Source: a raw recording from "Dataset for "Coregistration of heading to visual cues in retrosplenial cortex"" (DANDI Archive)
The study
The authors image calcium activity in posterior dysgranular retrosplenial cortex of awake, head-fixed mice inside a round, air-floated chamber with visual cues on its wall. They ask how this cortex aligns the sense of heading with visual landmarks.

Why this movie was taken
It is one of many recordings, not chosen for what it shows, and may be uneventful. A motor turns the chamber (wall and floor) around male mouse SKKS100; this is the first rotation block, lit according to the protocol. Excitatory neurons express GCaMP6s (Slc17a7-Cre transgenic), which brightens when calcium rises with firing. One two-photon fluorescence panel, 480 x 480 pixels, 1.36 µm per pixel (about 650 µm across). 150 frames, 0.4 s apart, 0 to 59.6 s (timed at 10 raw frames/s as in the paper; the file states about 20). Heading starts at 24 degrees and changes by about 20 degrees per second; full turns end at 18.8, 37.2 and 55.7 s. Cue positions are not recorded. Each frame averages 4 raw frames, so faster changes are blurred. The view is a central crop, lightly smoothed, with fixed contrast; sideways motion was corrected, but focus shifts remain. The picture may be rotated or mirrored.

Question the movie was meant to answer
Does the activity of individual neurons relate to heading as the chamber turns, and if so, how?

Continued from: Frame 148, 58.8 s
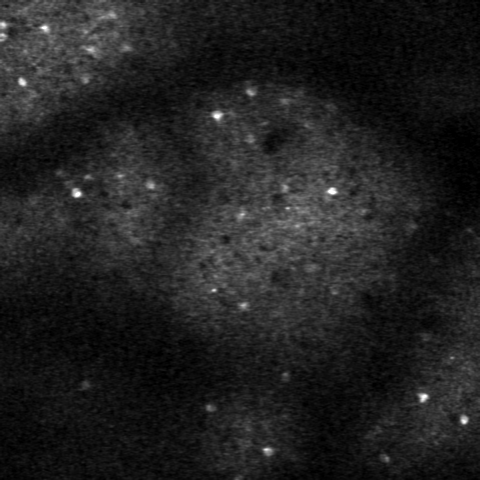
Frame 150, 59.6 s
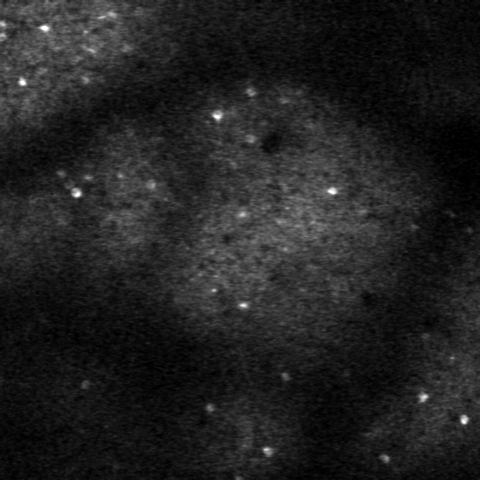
The neuron right of centre keeps its calcium high through these last 16 or so degrees, so it is probably still firing or only slowly clearing its burst; no neuron clearly starts a new one. A neuron was also bright here at these headings on the first turn, but it lay about 8 µm away and nothing was bright on the second, so firing locked to heading remains unproven.

The small soma to its left fades over both 0.4 s steps and is lost by 59.6 s, consistent with calcium clearance, although depth drift could do the same. The lower isolated left cell stays bright. The lower-edge soma dims, then rebounds sharply with only a slight rise in the surrounding neuropil, so a brief burst is possible but not secure.

Over three turns, individual neurons clearly differ in activity, but no convincing heading tuning emerges: apparent matches were loose, involved neighbouring cells or failed to repeat. Slow GCaMP6s decay, saturation, drift and the small number of turns could hide real tuning.

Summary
Retrosplenial excitatory neurons report spikes as somatic calcium rises that GCaMP6s follows and then loses over a second or so. In other work, this cortex receives visual input and contains head-direction cells (PMC6055052).

Over just over three chamber turns, somatic activity stayed sparse and mostly unsynchronised. A neuron right of centre was at the ceiling early and faded by 5.2 s, as a central cell fired a probable burst (gone by 8.8 s). Staggered rises at 14 to 19 s included the soma below and left of the dark gap, which then held near the ceiling until about 32 s. A neuron in the tissue to the left brightened abruptly at 26.8 s, a top-left soma from 40.8 s, and a soma right of centre at 53.6 s.

Beneath these single-cell events, the neuropil brightened in all patches together for about a second, by 6 to 16%, near 1, 4, 12, 19, 42, 48 and 50 s. Faint somata appeared with these surges and faded after them, as near 13, 40 and 51 s. The tissue's fine texture changed slowly over the minute and showed no abrupt jump at those fades, so shared activity is as good an explanation as slips in depth, although small slips remain possible. Only changes that differ from the shared signal are good evidence of individual firing.

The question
Only partly. Individual neurons clearly change activity during rotation, but none shows convincing heading tuning. Across 73 cell bodies, similarity between turns was no better than chance (4 passed p < 0.05, about 4 expected), although simulated cells firing once per turn would have been found.

The central cells that seemed to repeat are three different neurons: the 5 s cell, one about 9 µm away that brightened near 19 and 24 s and stayed visible from 34 s to the end, and one about 35 µm below that second cell, which fired at 42.4 s. The neurons right of centre at 1.2 and 53.6 to 59.6 s lie about 8 µm apart and are probably neighbours. Predictions failed for the tissue-left neuron (bright from 42.8 to 50.4 s) and the soma by the gap (53.6 s). Few turns, saturation and slow depth drift leave real tuning possible.

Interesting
1. The visible ensemble changes over the minute. Two lower-patch somata at 0.0 s are gone by 42.0 s, while the lower-edge and top-left cells seen then remain at 59.6 s. Ensemble drift is possible, but the neuropil's fine texture drifts too, so slow depth drift is likely to contribute. A structural red label and volumetric imaging would separate them.

2. Some neurons stay bright far longer than one GCaMP6s transient, such as the soma by the gap from about 17 to 32 s. This could be sustained firing linked to behavioural state rather than heading. Confidence is moderate, because saturation hides detail. Test with unsaturated data, pupil and locomotion tracking, and cell-attached recording.

3. Neuropil surges are shared across patches separated by vessel shadows. In visual cortex, neuropil fluctuations are also coherent over long distances (PMC5519560). Those near 4 and 42 s, with a weak one at 24 s, fall at similar headings, but the others do not, so a link to arousal or movement is more likely than to heading. Brain movement or brightness changes could mimic them. Confidence is moderate that they occur, low about their cause. Test with pupil and locomotion tracking and a calcium-insensitive label.

4. Two bottom-edge neighbours, about 35 µm apart, differ in prominence: the left dominates at 6.8 and 24.0 s, the right at 42.0 and 59.6 s. They could receive different inputs. Both brightened together near 50 s, so simple mutual competition is unlikely, and tilt or depth drift could mimic the exchange. Confidence is low. Test with longer depth-corrected recordings, then single-cell photostimulation.

